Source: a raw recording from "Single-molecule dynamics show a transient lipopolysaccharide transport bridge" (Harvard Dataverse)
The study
The authors film single dye-labelled subunits (LptA, B, C, D or E) of the machine that carries lipopolysaccharide (LPS) from the inner to the outer membrane, in bacteria inferred to be live Escherichia coli. Other recordings in the collection involve arabinose induction of LptC variants or an LptC-LptA fusion, or LpxC inhibition, with controls.

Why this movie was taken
It is one of many untreated Figure 1 recordings, apparently made to track each subunit. Grey is labelled LptC, the inner-membrane-anchored subunit; tag, dye and exact strain are unknown, as is the meaning of "3m" in the file name. Single panel, no cell outlines, no stimulus. 150 consecutive frames, 0.10 s apart (100 ms exposure), cover 0 to 14.9 s of a 60 s recording. The view is a spot-rich 30.7 µm crop at 0.080 µm per pixel, enlarged 2x, lightly smoothed, static background subtracted, fixed contrast; the brightest objects saturate. Only the cell side next to the coverslip is lit. There is no bleach or drift correction. Spots are diffraction-limited and can vanish by bleaching, blinking or leaving the lit zone; some may be dye stuck to glass. Brightness and spot counts cannot be compared between movies.

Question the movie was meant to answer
How do individual labelled LptC spots behave over time in untreated cells, and do they move?

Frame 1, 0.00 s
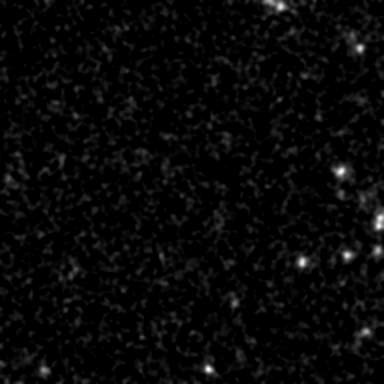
LptC is one link in the machine that moves LPS from where it is made, the inner membrane, to the cell surface. In E. coli, other work shows that the ATPase LptB powers LptF and LptG to pull LPS out of the inner membrane. LptC, anchored there by a single helix, receives it on its periplasmic domain and passes it to LptA, which forms a bridge to the LptD-LptE translocon in the outer membrane (PMC7237710). Motion can therefore report assembly: LptC outside a bridge should be able to diffuse in the fluid inner membrane, whereas LptC joined through LptA to LptD should be held nearly still, because outer-membrane proteins move very little; another inner-membrane protein, TolA, does lose its mobility when bridged to the outer membrane (PMC5852019). The recording tests which behaviour labelled LptC shows without any treatment.

At this moment roughly a dozen LptC spots stand out, sparse enough that most could be followed individually. Most are compact, which excludes only fast motion: diffusion at about 0.1 µm²/s would carry LptC roughly 0.2 µm in the 100 ms exposure, less than the width of a spot, while a much faster molecule would smear into the background and be missed. The close pair and the brightest spots may hold more than one dye. Without cell outlines, I cannot assign spots to cells or exclude dye on glass, and one frame cannot separate bridged from freely diffusing LptC.

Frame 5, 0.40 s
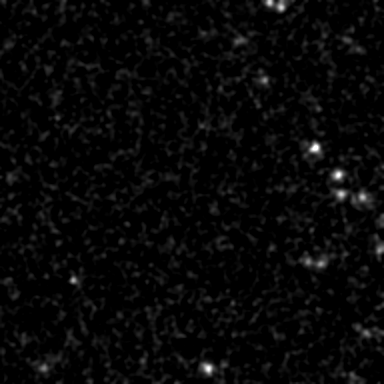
In these untreated cells, labelled LptC already shows differing behaviour. The bright spot near the lower edge stays within about 0.1 µm throughout, and several others also hold their places. Free diffusion at roughly 0.1 µm²/s, plausible for an inner-membrane protein, would give a typical displacement of about 0.4 µm in this time. The holding spots therefore fit LptC tethered in a bridge, though dye on glass would look the same. The upper bright spot in the crowded group shifts about 0.3 µm, perhaps from slow motion.

Other spots appear or vanish. One appears abruptly by 0.20 s beside that group and then barely moves, as if LptC slowed or its dye came out of a dark state. Another spot lower down creeps, disappears at 0.30 s, and is followed by two dim spots nearby. I cannot link these confidently: fast motion, blinking or a neighbour's arrival could each explain them. Disappearance alone does not show a bridge coming apart.

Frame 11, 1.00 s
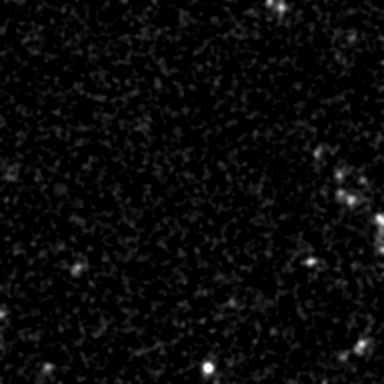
Labelled LptC continues to show two behaviours, and the contrast is now stronger. Near the lower edge, LptC has stayed within about 0.1 µm for a full second, when free diffusion at 0.1 µm²/s would typically have carried it about 0.6 µm. Two spots in the crowded group also hold their places, including the bright one that shifted earlier. This favours tethering, perhaps through LptA to LptD, although dye on glass still fits.

Elsewhere LptC appears mobile. The dim pair below that group draws together from about 1 µm apart, overlaps by 0.70 s and leaves one compact spot by 0.90 s. Inner-membrane diffusion could bring two molecules within optical resolution before one bleaches; overlap does not show binding.

The spot that appeared beside the group at 0.20 s stays in place while it dims and is lost by 0.80 s; a weak spot is then seen about 0.5 µm away. Several dyes bleaching, motion blur or movement out of the lit zone could explain this gradual loss, so it is not evidence of bridge release.

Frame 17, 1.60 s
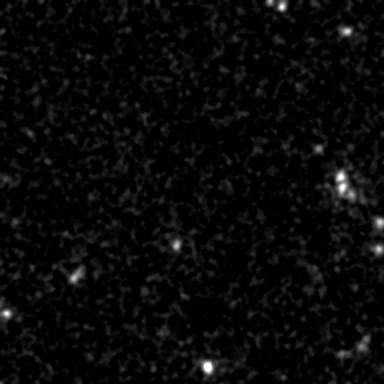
LptC in these untreated cells now shows a third, intermediate behaviour: slow wandering, between held and fast. Within the crowded group, one LptC spot stays put while the one below ends about 0.5 µm nearer to it over 0.6 s. Its approach is uneven, with a step of about 0.3 µm at 1.30 s and a step back at 1.40 s, as undirected diffusion in a confined patch would give, though an arriving neighbour could shift the apparent centre. The lower-edge spot still holds, so the whole field is not drifting.

The compact spot left by the earlier merging pair spreads into two lobes at 1.10 s, so both dyes may have survived the overlap. It then shifts about 0.7 µm in all, fades and is lost by 1.50 s, as bleaching or faster motion would produce.

Near the middle, a labelled LptC emerges dimly by 1.30 s and becomes compact at 1.50 s, having moved about half a micrometre in all by 1.60 s, in steps of about 0.1-0.2 µm. That suits slow diffusion; it probably slowed or entered the lit zone, and nothing yet shows it being captured by a bridge.

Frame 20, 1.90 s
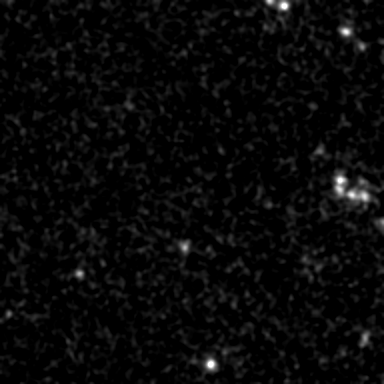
LptC near the lower edge, the best candidate for tethering so far, now shows that holding still can end. It spreads into two lobes about 0.6 µm apart at 1.70 and 1.80 s, then is compact again about 0.3 µm from its old position. An upper-right spot stays within about 0.2 µm, so the field did not drift. This weakens one dye stuck to glass, but a second LptC arriving, hopping of one molecule or a small cell movement could each explain it; bridge release is not shown.

In the crowded group, four LptC spots can now be resolved. The farthest brightens nearly in place from 1.70 s, at a position where LptC was already seen on and off during the first 1.4 s, so LptC slowing, entering the lit zone or recovering from a dark state could each explain it. The upper one, steady before, shifts about 0.3 µm.

Mid-field LptC moves about 0.4 µm in the first 0.1 s, then slows, as irregular diffusive steps would. One spot at the crop edge vanishes between frames, by bleaching, blinking or leaving view.

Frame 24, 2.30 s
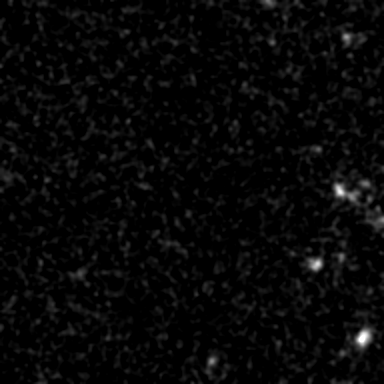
Labelled LptC again combines holding with movement, but a spot's brightness is proving a poor guide to one molecule's state. Near the lower edge, LptC holds within about 0.1 µm until 2.20 s, then drops abruptly to a dim spot about 0.1 µm away. This fits one of several dyes bleaching, which suits the earlier idea of a second LptC arriving, although blinking or a tilt out of the lit zone would look similar.

At the lower right, LptC brightens strongly while staying within about 0.3 µm, as if more labelled molecules arrived or the membrane came closer to the glass.

At mid-right, where the merging pair was lost earlier, two LptC spots emerge. One blurs at 2.20 s and is compact again about 0.4 µm away, consistent with a burst of diffusion; the other shifts about 0.4 µm toward it while fading. LptC returning to the same small area suggests one cell there, holding several molecules.

In the crowded group, the upper spot merges with its neighbour and the combined spot then dims. The upper-right spot, steady until 2.00 s, shifts about 0.5 µm, so its earlier stillness did not prove lasting tethering.

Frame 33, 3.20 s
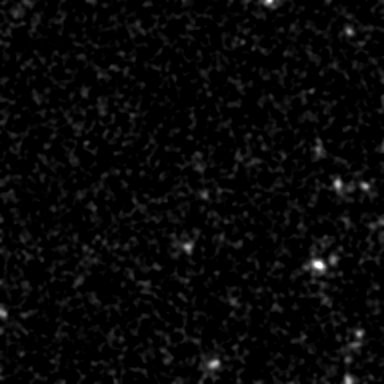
LptC now gives its clearest case of staying put while its signal changes. In the spot above the lower-right pair, the labelled LptC brightens and becomes compact by 2.40 s, is brightest at about 2.60 s, then dims, yet moves only about 0.2 µm in 0.9 s. Free diffusion at 0.1 µm²/s would typically cover about 0.6 µm, so tethering fits. The brightening could mean slowing, another molecule arriving or the membrane nearing the glass. Dim LptC appears about 1 µm to one side by 2.80 s and to the other by 3.20 s, perhaps one mobile molecule passing, but I cannot link them.

At the lower right, the bright LptC spot resolves into two by 2.60 s, which then dim and separate slightly. This supports several molecules sharing the spot, without showing that they were bound.

Lower-edge LptC nearly vanishes, then brightens again within about 0.3 µm, so bleaching alone, suggested earlier, no longer suffices; blinking, tilt or replacement by another molecule remain possible.

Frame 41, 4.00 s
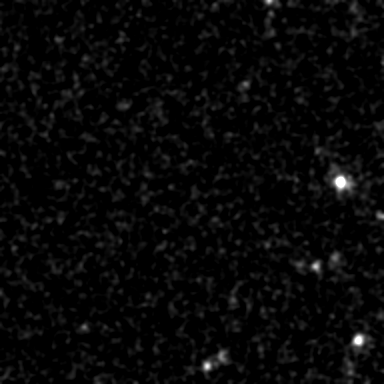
LptC here holds still while its signal rises, showing again that position and brightness are separate readouts. The right-hand spot brightens sharply between 3.30 and 3.50 s, just after a neighbour about 2 µm away disappears, and then stays within about 0.1 µm to 4.00 s. Free diffusion at 0.1 µm²/s would typically cover about 0.4 µm, so tethering fits. That neighbour is an unlikely source, because diffusion at this rate covers only about 0.3 µm in the 0.2-0.3 s available; a dark dye recovering, a nearer molecule slowing or the membrane nearing the glass are easier explanations.

Lower-edge LptC blurs at 3.70 s, then resolves into two spots whose separation grows from roughly 0.7 to 1.4 µm. This supports at least two mobile molecules, making one hopping LptC less likely here.

In the pair above the lower-right spots, the brighter LptC dims while its neighbour brightens, so they match by 3.40 s; both drop at 3.50 s, as bleaching, blinking or motion within the exposure could produce. The neighbour stays bright to 3.70 s and is still visible at 4.00 s, dimmer, after wandering by about half a micrometre, weakening my suggestion of a molecule merely passing. The lower-right pair blurs and becomes one bright spot, showing overlap but not binding.

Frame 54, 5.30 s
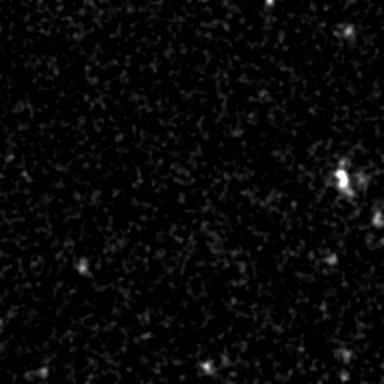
Labelled LptC near the lower edge now holds longer than at any time since its pair separated, staying within about 0.1 µm for 1.3 s while its partner fades. Free diffusion at 0.1 µm²/s would typically cover about 0.7 µm, so my reading of two mobile molecules now fits only their separation. The remaining LptC may have been tethered, perhaps in a bridge, though sticking to glass would look alike.

In the mid-right pair, the gap narrows to about 1.4 µm, then one spot disappears between 4.30 and 4.40 s without the two merging, while the other keeps its brightness. Bleaching, blinking or rapid departure of one molecule fits better than joining. The survivor wanders within about 0.4 µm until 5.10 s, flickers out and returns nearby, so it is either loosely held or diffusing in a small area.

The brightest spot elongates and changes shape around a nearly fixed centre, with dim neighbours appearing by 4.90 s, so several LptC molecules probably move within a small area.

Lower-right LptC loses most of its signal within 0.2 s, through bleaching or rapid dispersal. At the left, LptC emerges and shifts about 0.9 µm in 0.4 s, consistent with diffusion.

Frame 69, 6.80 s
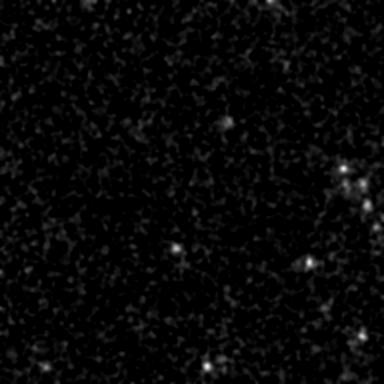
LptC held at one site and LptC moving freely now contrast sharply. Near the lower edge, LptC has stayed within about 0.1 µm for 2.8 s, when free diffusion at 0.1 µm²/s would typically carry it about 1.1 µm. A lasting bridge fits, although glass-stuck dye is still possible. A dim neighbour, clear again at 6.30 s about 1.5 µm away and later about 1 µm away, may be the faded partner returning.

The brightest spot is compact at 6.00 s, drops and smears by 6.30 s, then gives way to several dim spots spread over about 2 µm. This supports several overlapping mobile LptC molecules moving apart; some were already nearby, and bleaching may add to the loss.

Beside it, LptC shifts about 1.1 µm between 5.60 and 6.30 s while fading, as diffusion would allow. Another LptC, higher up, wanders about 0.7 µm in 1.2 s. At mid-right, LptC vanishes by 6.00 s and a spot appears about 2 µm away by 6.20 s, too far for slow diffusion to link them; a different molecule is the simpler reading.

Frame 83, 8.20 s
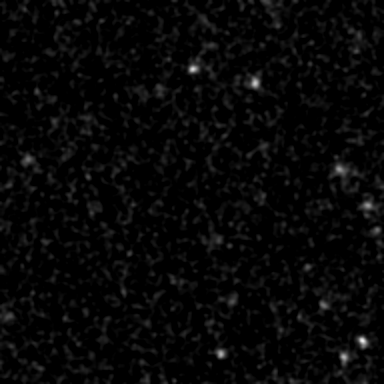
The longest-held LptC, near the lower edge, goes dark without moving far from its site: it stays within about 0.2 µm until 7.30 s, about 3.3 s in all, and is absent by 7.50 s. A tethered LptC whose dye bleached or blinked would do this, but so would glass-stuck dye, or LptC released and moving too fast to see, so bridge lifetime cannot be read from it. Its neighbour remains dim until 8.00 s and is compact at 8.20 s.

A dim LptC above the lower-right pair holds within about 0.2 µm throughout these 1.4 s, when free diffusion at 0.1 µm²/s would typically cover about 0.75 µm. Farther above it, at mid-right, a bright LptC holds within about 0.3 µm until 7.60 s; it is brightest at 7.40 s, then fades over several frames near the same place, so bleaching or blinking fits better than a visible departure.

In the crowded group, one LptC spot is missing from 7.60 to 8.10 s, then reappears within about 0.1 µm. Blinking fits, as does another molecule reaching the same site. High in the field, another spot similarly disappears at 7.70 s and returns, so disappearance need not mean bleaching or permanent departure.

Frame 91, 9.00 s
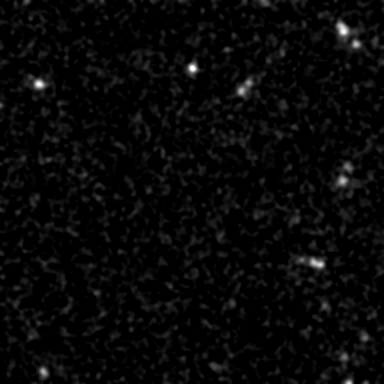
LptC is held at several well-separated sites at once. The high central spot, the dim spot above the lower-right pair and that pair's lower member each stay within about 0.1-0.2 µm for most of these 0.8 s, when free diffusion at 0.1 µm²/s would typically cover about 0.6 µm. The dim one appears to be the site followed since 6.80 s, making about 2.2 s in all. Bridges to LptD fit, but so does dye on glass.

Other LptC moves. The lower-edge neighbour creeps about 1 µm while fading. At mid-right, LptC is compact at 8.90 s, then stretches and gains a dim neighbour about 1.1 µm away, through a hop plus an arrival or overlapping molecules separating.

Beside the high central spot, two LptC positions about 0.9 µm apart go dark one after the other, by 8.70 and 8.80 s, and are both bright again at 9.00 s. Because they darken separately, independent blinking or brief fast motion is enough to explain it, and a shared cell movement is not needed. On the far left, a new spot also flickers nearly in place, so such dimming again says little about bridge release.

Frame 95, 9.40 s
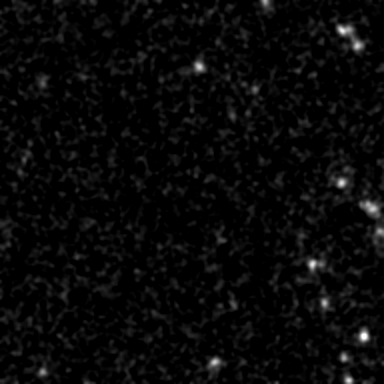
LptC that looked tethered has moved on: the high central spot, held for 0.8 s in the last interval, dims, nearly disappears at 9.20 s and returns by 9.30 s about 0.5 µm away. A short burst of diffusion followed by slowing fits, as would a different molecule appearing nearby, so bridge release is not shown. The lower two lower-right spots stay within about 0.2 µm, arguing against field drift.

The pair beside the central spot merges at 9.10 s, separates to about 1.1 µm by 9.30 s and fades, again showing overlap without lasting attachment. Near the right edge, LptC appears abruptly at 9.10 s, spreads into two lobes and then becomes brighter, probably several mobile molecules.

By contrast, the uppermost lower-right LptC and one at the lower edge brighten almost in place. Slowing, dye recovery or membrane approaching the glass could do this. Far-left LptC flickers and fades at its site, favouring blinking or bleaching over visible departure.

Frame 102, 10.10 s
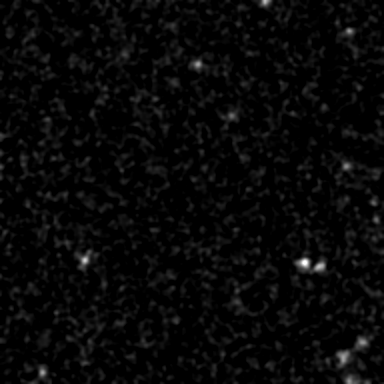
Labelled LptC at mid-right shows several molecules sharing a small area without staying together. Its two overlapping spots merge by 9.60 s, spread into three dim lobes at 9.80 s, then form two compact spots, whose gap grows to about 1.3 µm. One brightens sharply at 10.00 s, as slowing or dye recovery could cause. The right-edge cluster likewise resolves into three spots before fading, supporting the earlier idea of several mobile molecules.

Other LptC holds. The lower-left spot stays within about 0.1 µm for 0.7 s and has been at this site since about 8.50 s, 1.6 s in all, when free diffusion at 0.1 µm²/s would typically carry it about 0.8 µm. The high central LptC, after its earlier jump, stays within about 0.3 µm. Mobile LptC that pauses at new sites, perhaps in bridges, would look like this, but cannot be told from confined diffusion.

Above the right-edge cluster, one LptC fades by 9.80 s as another brightens about 1 µm away. Both are visible together at 9.70 s, so this is two molecules trading brightness, not one moving. Far-left LptC brightens again at 9.50 s, so its fading was not complete bleaching, unless a different molecule arrived.

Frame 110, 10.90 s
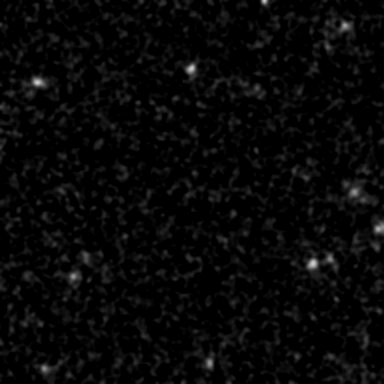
At the left, what looked like one held LptC proves to be more than one signal, so stillness there need not mean a single tethered molecule. The spot elongates by 10.50 s and shows two lobes about 1 µm apart at 10.60 s. From 10.70 s LptC is seen about half a micrometre from the old site and also almost 2 µm farther along, where LptC was already seen near 1.6 s. A molecule diffusing away from a neighbour fits, but so does a new dye appearing at that second site.

Near the right edge, LptC lights up at several sites along a curved line about 7 µm long by 10.50 s, perhaps following one long cell or a chain of cells. Two neighbouring sites hold within about 0.3 µm from 10.40 to 10.60 s as their brightness varies, consistent with tethering or confined diffusion.

The mid-right pair blurs at 10.30 s and almost disappears by 10.50 s. Two spots return one after the other, by 10.60 and 10.70 s, displaced by about 0.5 and 1 µm with a wider gap than before. Moving separately within the same cell, or being replaced, explains this better than a shared cell movement. At the lower left, LptC still holds within about 0.1 µm, now for 2.3 s by 10.80 s, so the whole field did not drift.

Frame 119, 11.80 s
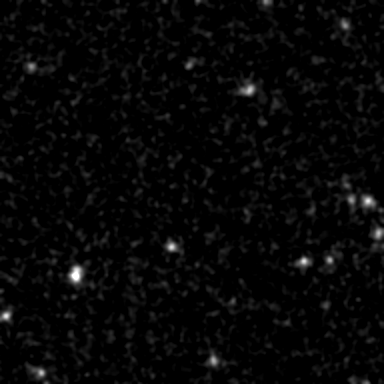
Two pairs of labelled LptC now show one molecule staying near its site while its neighbour moves, in opposite directions. At mid-right, one LptC stays within about 0.2 µm for 0.9 s while the other creeps about 0.7 µm away, brightening until 11.60 s and then dimming. Their independent motion argues against cell movement. The held one may be tethered, and the creeping one diffusing slowly.

At the left, the pair that came apart closes from almost 2 to about 1.2 µm, then forms one brighter, elongated spot by 11.80 s while its lower member hardly moves. Both dyes probably still contribute, and overlap does not show binding.

High central LptC flickers, missing at 11.10 s, back by 11.30 s and missing again at 11.50 s, before a dim spot returns by 11.70 s about 0.4 µm away, through blinking, brief diffusion or replacement. Near the middle, LptC emerges and brightens almost in place from 11.50 s, within about 0.1 µm of where LptC was seen between 5.70 and 6.10 s. Slowing or dye recovery would produce this, and so would a second molecule reaching the same site; no capture by a bridge is visible.

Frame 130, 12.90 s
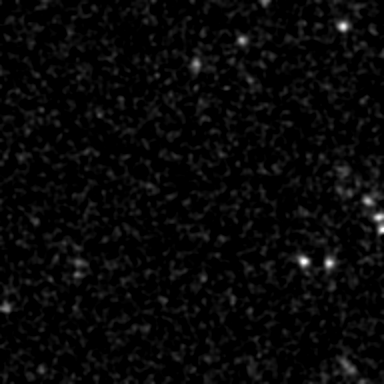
Several LptC molecules end a hold by going dark at their own site, while others stay on. Near the middle, the LptC that emerged at 11.50 s stays within about 0.1 µm until 12.40 s and is gone at 12.50 s. Beside the high central spot, LptC elongates and brightens at 12.00 s, becomes compact by 12.40 s, and fades within about 0.4 µm; the high central LptC itself remains. Bleaching of tethered molecules fits, as does release into fast motion, so bridge lifetime stays unreadable. At the left, the overlapping pair loses most of its signal within 0.2 s, leaving a dim remnant close by, as if one dye bleached or left.

At mid-right, the held member of the pair has kept within about 0.1 µm from 10.80 to 12.80 s, when free diffusion at 0.1 µm²/s would typically cover about 0.9 µm, while its partner keeps shifting. Near the right edge, one LptC likewise holds within about 0.2 µm for 1.1 s. Neighbouring spots come and go on one side, then two appear below it by 12.70 s. This fits mobile LptC around a tethered one, though blinking could contribute. At the lower right, a smear suggests LptC moving within one exposure, or overlapping molecules.

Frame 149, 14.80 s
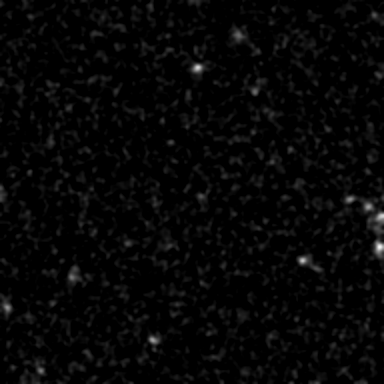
LptC now holds at several sites at once while neighbours move, the clearest mixture so far. At the right edge, two LptC spots about 1.6 µm apart each stay within about 0.2 µm to 14.20 s, and the lower of them to 14.80 s. The upper one has kept within about 0.1 µm since 11.60 s, 2.6 s in all, when free diffusion at 0.1 µm²/s would typically cover about 1 µm. Tethering, perhaps through LptA to LptD, fits, but so does dye on glass. It then shifts about 0.4 µm, while signal below them ends about 1.3 µm farther along, by slow motion or replacement.

In the mid-right pair, one LptC vanishes by 13.70 s. The other glides about 1.2 µm between 13.60 and 14.20 s in steps of about 0.1-0.3 µm, roughly what 0.1 µm²/s would give per frame, so this is LptC diffusing in view. It has two lobes at 14.30 s, and by 14.70 s one spot is back at the old site with another about 0.9 µm away.

High centrally, LptC wanders within about 0.4 µm of its site while two dim neighbours appear, one brightening as the other is lost. At the lower edge, LptC holds within about 0.2 µm from 13.20 to 14.30 s, then shifts about 0.6 µm over the next 0.4 s and is gone at 14.80 s. A tether letting go would look like this, as would a second molecule taking over.

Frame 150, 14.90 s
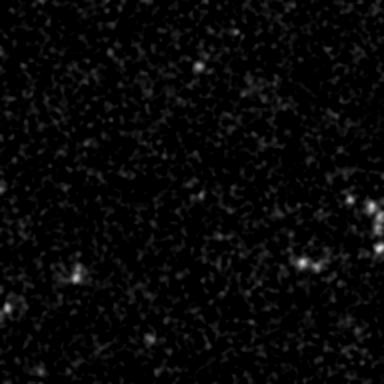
Labelled LptC at mid-right now looks like a held molecule with a mobile neighbour. The main spot shifts only about 0.2 µm, while the faint tail beside it becomes a compact second spot about 1.1 µm away. Seeing both at once favours two molecules over one hopping and returning, although a hop within a single exposure could also leave two lobes. The main spot itself was travelling within the last second, so it is paused rather than lastingly fixed.

Near the right edge, the top and bottom LptC spots stay within about 0.1 µm while the signal between them reshapes: one spot brightens with a shift of about 0.3 µm, and a blurred one resolves into two lobes. Toward the lower edge, a dim LptC steps about 0.2 µm. Free diffusion at 0.1 µm²/s would typically cover only 0.2 µm in 0.1 s, so stillness here adds little evidence for tethering.

These 14.9 s show that labelled LptC moves, pauses and sometimes holds for seconds in untreated cells. Bridging could explain the holds, but the spots alone cannot prove it.

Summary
LptC receives LPS extracted from the inner membrane by LptB, F and G and passes it to LptA, which bridges to LptD-LptE in the outer membrane (known from other E. coli work, PMC7237710). LptC outside a bridge should diffuse; bridged LptC should be nearly still. In these untreated cells, labelled LptC showed a mixture. It held within about 0.1-0.2 µm near the lower edge (4.0-7.3 s), at the lower left (8.5-10.8 s), at mid-right (10.8-12.8 s) and near the right edge (11.6-14.2 s), when free diffusion at an assumed 0.1 µm²/s would typically carry it about 0.9-1.1 µm. Elsewhere LptC shifted 1.1 µm (5.6-6.3 s), crept 0.7 µm (10.9-11.8 s) or glided 1.2 µm in small steps (13.6-14.2 s). Some holds ended in darkness at the site, and two were followed by visible displacement (high central, 9.1-9.3 s; lower edge, 14.4-14.7 s). Spots seen per frame did not decline over the 15 s, so losses were matched by returns: blinking, diffusion in and out of the lit zone or slowing, not bleaching alone, shaped what was seen.

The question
Partly answered. Labelled LptC moves, pauses and sometimes holds for seconds. Among followed spots of moderate brightness, about a quarter of one-second stretches scattered by less than 0.1 µm, against nearly all in a companion LptD recording, so held LptC can be as still as the outer-membrane subunit while most LptC is not. Neighbours moved independently, so field drift is not the cause. The movie does not show why LptC holds: bridging, confined diffusion and, for some spots, dye on glass remain possible. The dim spot held from 6.7 to 9.6 s is one doubtful case, because its average signal is spot-sized rather than cell-shaped. Fast molecules may be missed, spots can contain several dyes, and identities were often uncertain, so neither the bridged fraction nor bridge lifetime can be read here.

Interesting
1. LptC signal recurs at the same places: near the middle within about 0.1 µm at 5.8-6.1 and 11.5-12.4 s, and at the lower left from 0, 4.7 and 8.5 s. Averaged over time, most signal falls in patches about 1-1.5 µm wide and up to about 4 µm long, like cells. Recurrence could mean long-lived assembly sites, or repeated detection of one blinking dye. Confidence: moderate for recurrence, low for cause. Test: map sites with cell outlines and labelled LptD, comparing bridge-defective LptC.

2. LptC that held and then moved (9.1-9.3 and 14.4-14.7 s) may be bridges letting go. A different molecule taking over fits too. Confidence: low. Test: sparser labelling, longer tracks, and asking whether such switches change when LptA or LptD is limiting.

3. LptC sites follow a curve near the right edge, about 7 µm long at 10.5 s and also present in the average of the whole movie, perhaps one long cell or a chain. Confidence: high for the arrangement, low for the cause. Test: phase contrast plus a membrane stain, asking whether LptC holds depend on position along the cell.

